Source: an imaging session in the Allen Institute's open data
# Motor cortex neurons forced to fire for water still answer to drinking, and show no sign of wiring together

In this session the mouse had only to lick for its water. A laser made ten neurons in its motor cortex fire together, and their firing brought a water spout to its mouth. Ten other neurons were driven just as often and earned nothing. If firing together just before a reward were enough to bind cortical cells into an assembly, the first ten had fifty chances.

They showed no sign of it. Both groups grew about a fifth to a quarter weaker, and neither developed detectably stronger internal links. Some cells did change within a fraction of a second, in step with the animal's own behaviour. One neuron lost half of its light-driven response when drinking began, with the light still on. Another was active through the waits and was quiet after almost every reward. All of this comes from twenty hand-picked cells in one mouse on one afternoon.

## The circuit and the experiment

The cells lay 125 µm deep in primary motor cortex, in the upper part of layer 2/3, in a head-fixed seven-month-old female. Excitatory neurons in this layer contact one another sparsely and also drive inhibitory neurons that restrain their neighbours. In this mouse they carried both a calcium indicator, GCaMP6m, and a light-gated channel, ChRmine. They could therefore be watched, 16.5 times a second, and made to fire by focused light. Activity is given as ΔF/F, the percentage rise in fluorescence above rest.

Other work has shown that mice can learn within minutes to raise the activity of a chosen layer 2/3 motor cortex neuron for reward, and that local connectivity changes from one daily session to the next (Daie and colleagues, 2026 preprint, PMC12991118). Here the activity was imposed instead. For 15 minutes, one group or the other was driven for about 1.75 s, every 6 to 12 s, in irregular order. The rewarded group was driven 50 times and the unrewarded group 51 times. The mouse collected 49 rewards, missing only the last. Its earlier training is not known.

For about five minutes before and after the task, the cells were briefly flashed one at a time, roughly 25 times each, to see which others responded. The session notes list four targets for each flash, so "alone" here means alone among the recorded cells. The times of the group stimuli and the target of each flash are inferred from the responses, which were large and rarely ambiguous.

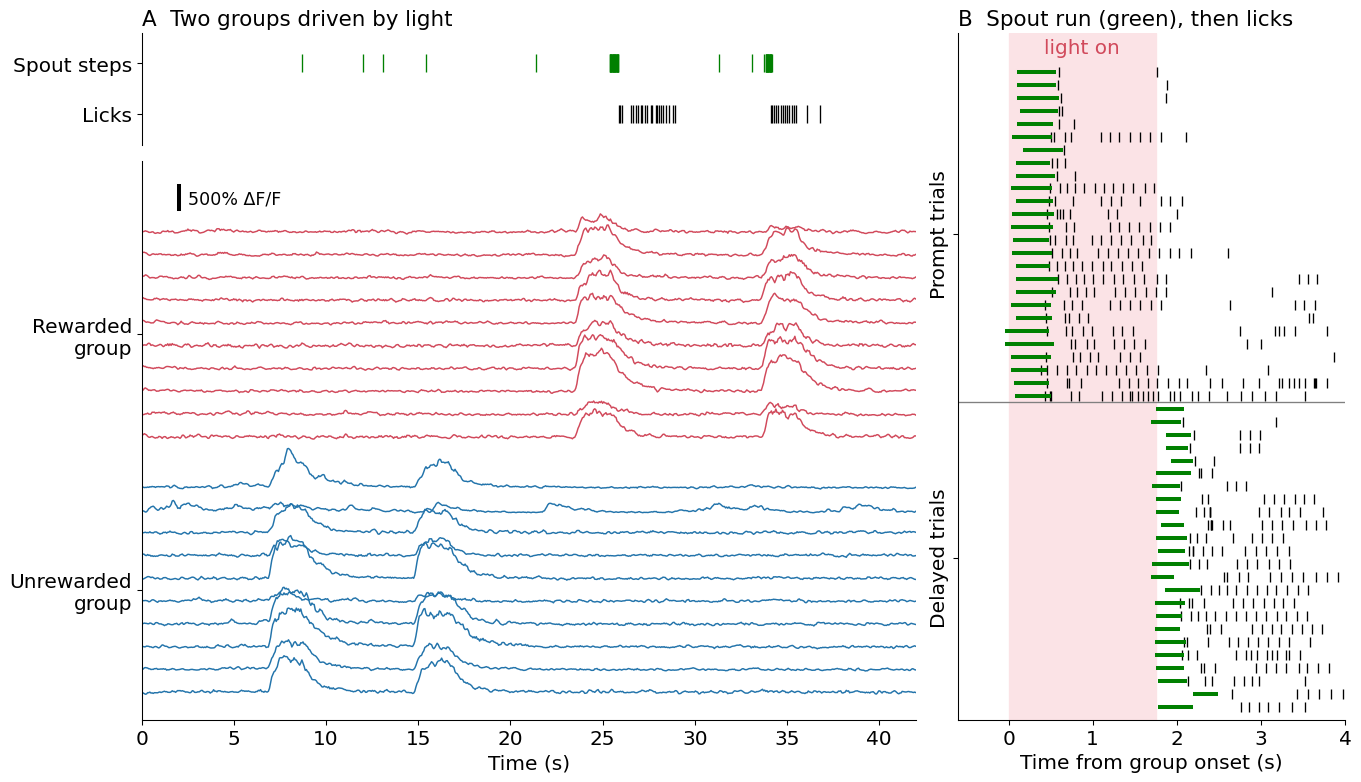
The task had a useful quirk, visible in panel B. When the rewarded group was driven twice in a row, the spout set off at once, and water came 0.60 s after the cells began to fire. These are the 26 prompt trials. When the unrewarded group had been driven last, or on the very first trial, the spout waited until the light ended and water came at 2.21 s. These are the 24 delayed trials. The cause was presumably in the apparatus. The result is that the same cells were driven sometimes while the mouse drank and sometimes while it was still waiting.

During waits the spout also crept forward by occasional single steps with no evident neural cause. Late in the session the lick sensor stayed in contact through whole bouts, so those rows show few licks.

## 1. Ten cells firing hard barely excite the other ten

Driven cells reached a median of 480% ΔF/F, ranging from about 90% to 710%. Meanwhile the cells of the other group changed by a median of 3%. Nineteen of the twenty changed by no more than 14% on average, little enough to be glow from surrounding tissue. The exception was the one cell with frequent activity of its own, which dimmed. Left alone, most cells were quiet, although single spikes would have been missed. In 388 s between stimuli, ten of the twenty never produced a transient above 100%, and only one did so more than twice a minute.

Within a group the cells rose in a repeatable order. The fastest reached half its plateau in 0.11 s, the median cell in 0.25 s and the slowest in 0.53 s. The order held between alternate trials (rank correlation 0.69). It need not be a chain of cells exciting one another. Flashed alone, all twenty reached half height within 0.03 s of the same latency, so each could answer the light quickly. More likely, the group stimulus gave some cells less net drive, and their calcium took longer to build.

The lack of spread fits what is known from barrel cortex, where driving small sets of pyramidal cells is balanced by suppression of their neighbours (eLife 2020, PMC7695456). Suppression itself would be hard to see in most of these cells, because a quiet cell cannot get much dimmer.

## 2. Drinking can halve a cell's response to the light

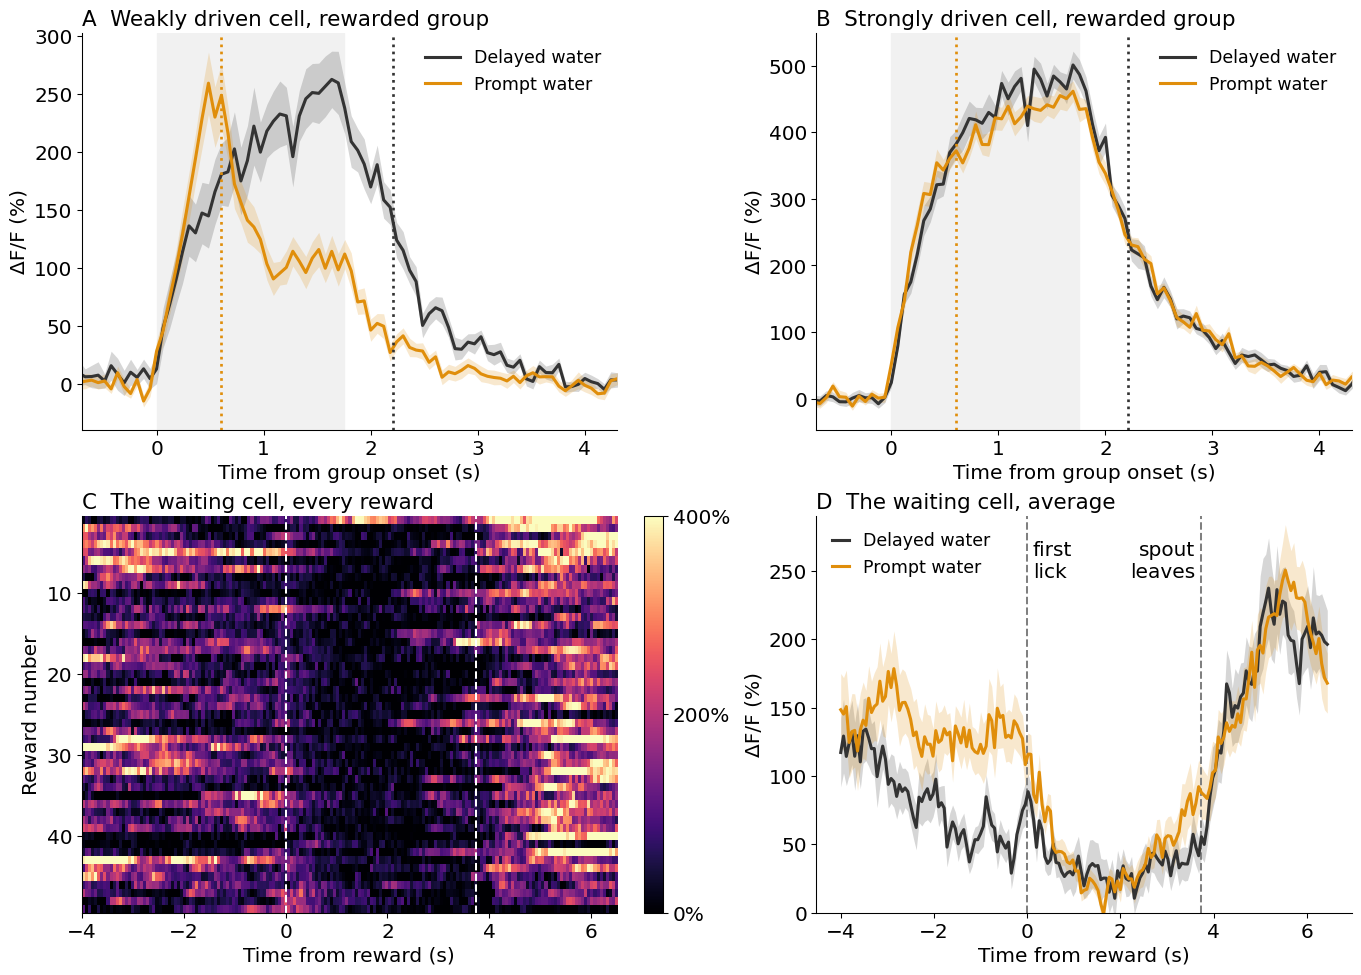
Panels A and B show two cells of the rewarded group. Grey marks the light, and dotted lines mark the typical time of water. One of the group's two weakly driven cells behaved quite differently on the two kinds of trial. While the mouse was still waiting, it climbed steadily until the light ended. When the spout came promptly, it began alike but then rose faster, averaging 215% against 148% between 0.3 and 0.6 s. It peaked about 0.1 s before the first rewarded lick. Within 0.4 s its signal had halved, about as fast as it decays when the light goes off, so it probably stopped firing almost completely for a moment.

Late in the stimulus this cell averaged 107% during drinking and 237% during waiting. Its signal fell in mid-stimulus on all 26 prompt trials, but on only 4 of the 23 delayed trials that followed the other group. The difference was still twofold in the final third of the trials.

Two other cells, one weakly and one strongly driven, showed a clear but smaller dip. In all, seven of the ten rose significantly less through the stimulus on prompt trials, and one rose more. Most strongly driven cells, like the one in panel B, lost little. After the first cell, the largest loss late in the stimulus was 22%.

Prompt trials were also repeats, so fatigue is a rival explanation. The unrewarded group provides the control, because it too was often driven twice running, without water. Its repeated responses were about a tenth smaller. But repetition changed the rise through the stimulus in none of the ten, and it never produced an early boost.

Brain movement is harder to exclude. Drinking shifted the tissue sideways by only about 0.7 µm, far less than a cell's width. On delayed trials it did not hasten the fading of the first cell's signal, as a loss of focus would have. But movement in depth was not measured, and it could have carried a cell partly out of the stimulating light.

The likely mechanism is that light and natural synaptic input add together. The approach of the spout, or the preparation to lick, supplies extra excitation. Drinking then brings inhibition or withdraws excitation. A cell held just above threshold reveals both phases, whereas a cell driven hard, with its indicator near saturation, tends to hide them. On this reading the light exposes input that a normally quiet neuron receives but seldom turns into spikes.

## 3. One neuron is active during the wait and quiet during the drink

The only cell with frequent activity of its own belonged to the unrewarded group (panels C and D). Measured from its quietest level, it averaged 141% while the mouse waited and 31% from 1 to 3.3 s after water. It was below its waiting average after 48 of 49 rewards. None of 2,000 random shifts of the trace in time produced a dip as deep.

The cell was quietest about 2 s after water on both kinds of trial, although on delayed trials much of its fall came before the water did. It began to recover as drinking wound down. It then surged after the spout withdrew and a cue began the next trial, peaking at about 225% some 1.8 s later. The other nine cells of its group dimmed by only 3 to 13% during drinking. This cell's raw brightness nearly halved, so a general darkening of the image cannot explain it.

The cell resembles the motor cortex neurons that follow particular phases of a trial in the voluntary version of this task (PMC12991118). Whether it reflects expectation, posture or some movement made while waiting is unknown, since there was no video. Together with the previous finding, it suggests that drinking lowers the drive to at least part of this circuit, whether the firing is natural or imposed.

## 4. The mouse shows no clear sign of noticing the stimulation, but one cell does respond

On delayed trials the rewarded group gave more than 1.7 s of warning that water was coming. The mouse gained nothing measurable from it. Its first rewarded lick came a median of 65 ms after the spout arrived, against 47 ms on prompt trials (p = 0.13). On both kinds of trial it first touched the spout 0.38 s after the spout set off. Licks that quick must have been launched during the approach, which lasted 0.3 to 0.4 s and was an obvious cue in itself.

The sensor could not register licks at a distant spout, so the small brain shift that accompanies drinking is a second, coarser witness. Between 1.2 and 2.2 s after the cells began firing, the brain had moved 0.57 µm on prompt trials. On delayed trials it had moved 0.08 µm, in the opposite direction. Nothing resembling a drinking bout began before the spout came, although a few licks could have escaped a measure taken only every 1.3 s.

The waiting cell did change. On delayed trials it fell from 92% to 52% while the rewarded group fired, before the spout's run (p = 0.02). It was already drifting down beforehand, but it ended well below the 109% it averaged at comparable moments of waiting, and was lower on 20 of 23 trials. That could be anticipation. It could equally be local inhibition recruited by the driven group, showing in the one cell active enough to reveal it.

Trained mice can detect the activation of about 14 pyramidal cells in barrel cortex (PMC7695456). Ten motor cortex cells may fall short of that, or the moving spout may have left the mouse no reason to attend to them.

## 5. Responses fade, whatever they earn

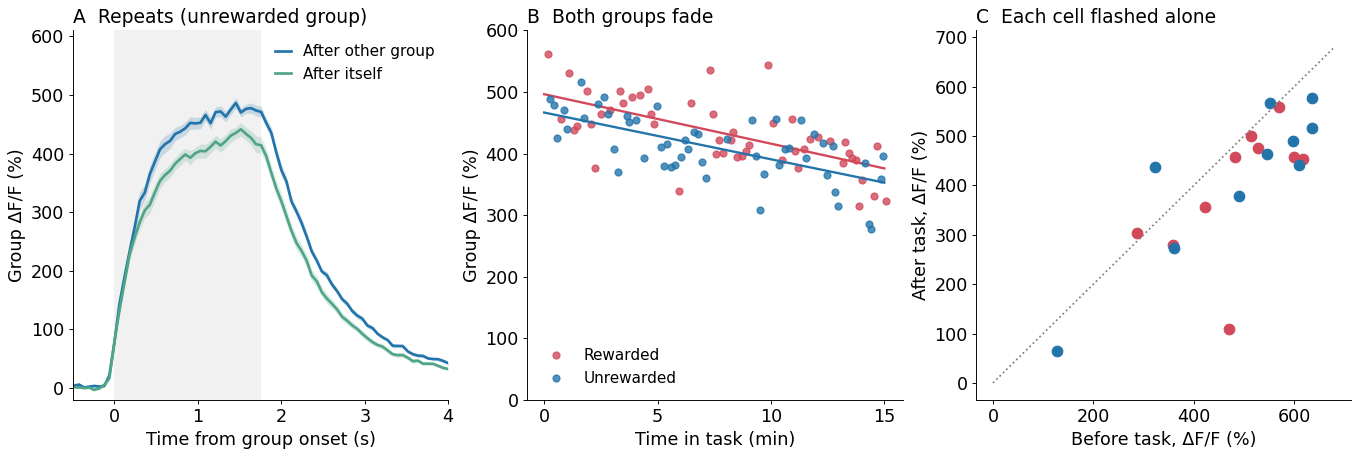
When the unrewarded group was driven twice running, typically 9 s apart, its response was 11% smaller than when the other group had come in between (p < 0.001, allowing for the slow decline). All ten cells changed in that direction. This may be fatigue. But repeats also came longer after water, typically 18 s against 7 s, so a recent drink may instead have left the cells more excitable. The rewarded group does not settle the matter. It lost 6% on repeats (p = 0.025), but the loss appeared only once drinking had begun.

A slower loss ran through the whole task. From the first ten stimuli to the last ten, the rewarded group fell from 469% to 373%, and the unrewarded group from 471% to 355%. Those are losses of 21% and 25%, at indistinguishable rates. Resting brightness fell by only 2 to 5%, too little for simple bleaching to account for them. Afterwards, 17 of the 20 cells responded less to their single flashes. The median loss across all cells was 16%, with no difference between groups (p = 0.73).

Reward therefore gave no measurable protection. The decline had also begun before any reward, since responses slipped by about 11% during the first round of flashes. The simplest explanation is desensitisation of the light-gated channel. For a related channel, thought to be more susceptible than this one, even the imaging laser can cause it (Neurophotonics 2026, PMC12831606). Slow after-hyperpolarisation could add to the effect over seconds, and a drift in focus or waning arousal to the effect over minutes. None of these requires learning.

## 6. A few cells seem to have strong followers, but two vanish when the whole group fires

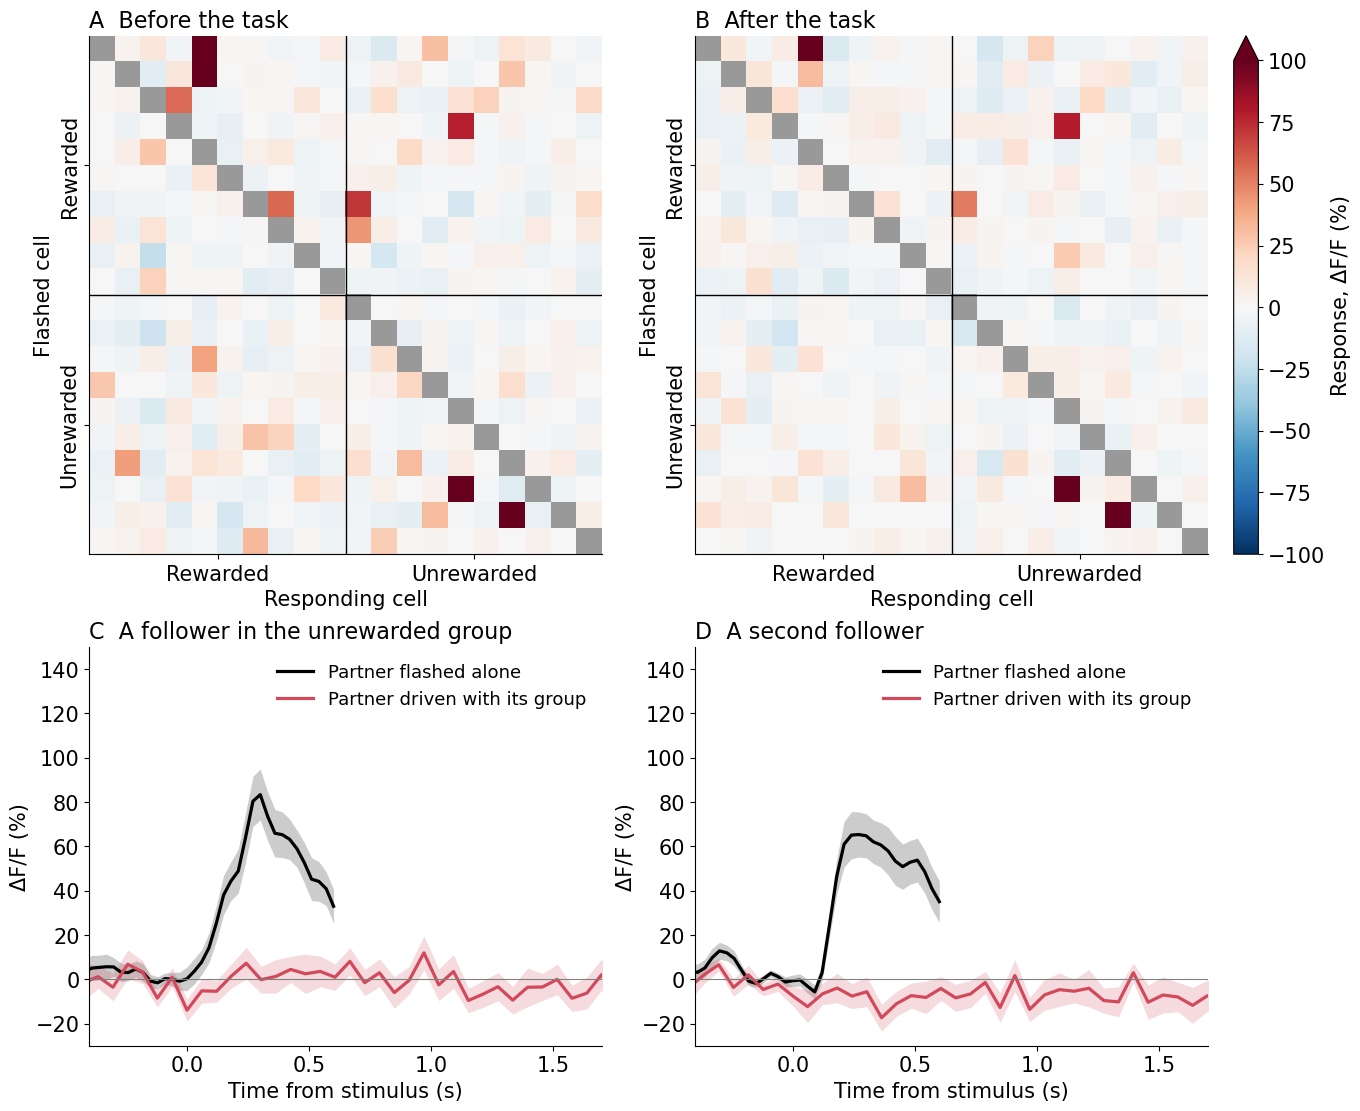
Flashing a single cell raised its own signal by a median of 520% and left most others untouched. Before the task, 18 of the 380 possible directed pairs (4.7%) showed a clear positive response, after allowing for the number of comparisons. Sixteen of these were detectable again afterwards, at a looser threshold. One pair showed suppression, which did not recur.

Three links were very large. Their followers reached 230 to 250% and responded on nearly every trial before the task. Each ran in one direction only, with a reverse response of about 2%. That rules out one cell having been recorded twice.

It is tempting to call the strong links powerful synapses, but three observations argue against it. First, the three followers rose within about 20 ms of the time they took when flashed directly, although imaging this slow could miss a synaptic delay. Second, another source cell lost 77% of its own response between the two rounds, yet one of its followers fell only from 72% to 52%. Its other follower did fall in proportion.

Third, the two strongest links between groups failed when they should have been most obvious (panels C and D). Before the task, two unrewarded cells responded with 78% and 72% when their partners in the rewarded group were flashed alone. During the task those same partners were driven to more than 500%, for far longer, along with the rest of their group. On delayed trials, free of drinking, the followers' early responses were 3 ± 5% and −9 ± 5%. Both links were present again after the task. The three largest links lay within groups and could not be tested this way.

Two explanations remain. Ten cells firing together may recruit enough inhibition to cancel the excitation that one cell delivers. Or the single flashes may have struck the follower directly, perhaps on a dendrite, in a way the group stimulus did not. The flashes used a different power setting and had four listed targets each, which makes stray activation more plausible. I favour that explanation for the largest links. Without the cells' positions it cannot be settled. Either way, the map made one cell at a time did not predict what the group did.

## 7. Fifty rounds of firing together leave no detectable strengthening

The map after the task looked like a fainter copy of the map before it (panels A and B). The two correlated at 0.88, mostly because of the few large links. Of the 17 links that were clear with both rounds taken together, 15 shrank, and the median link kept about half its size.

Average influence among the rewarded cells fell from about 5% to 2% ΔF/F. Among the unrewarded cells it fell from about 6.5% to 4%. The two changes did not differ reliably, and an advantage for the rewarded group of more than about 2.4 percentage points is unlikely. That is a loose limit. Two large links in each group, the kind most suspect as stray light, supplied most of the starting averages. The remaining pairs averaged only 1 to 2%, so their influence could have doubled unnoticed.

Influence between groups also fell slightly, not reliably less than within groups. Nor did either group begin to fire as a unit unprompted. Between stimuli, no more than two cells of a group were ever strongly active at once.

Links shrank proportionally more than direct responses did. A spike threshold would produce that pattern, because a modest loss of drive removes marginal responses first. Synaptic depression is also possible. In slices of visual cortex, repeated co-activation first depresses connections and strengthens them only after about 20 minutes of rest (eLife 2022, PMC9197391). The second map here began about a minute after the task and ended within seven, so delayed strengthening would have been missed. Changes too small to make a quiet cell fire would have been missed too.

## What the session suggests

In this mouse, imposed firing followed by reward was not enough to build a detectable assembly in a quarter of an hour. Yet the driven cells remained part of a working circuit. Under the same stimulus, a weakly driven neuron rose as water approached and fell as it was drunk, all within one second.

My guess is that this is where imposed firing differs from voluntary learning. When a mouse raises a neuron's activity itself, the inputs that caused the firing are active just before the reward and can be strengthened. When light does the work, the cells fire without those inputs, and the animal has nothing it needs to change.

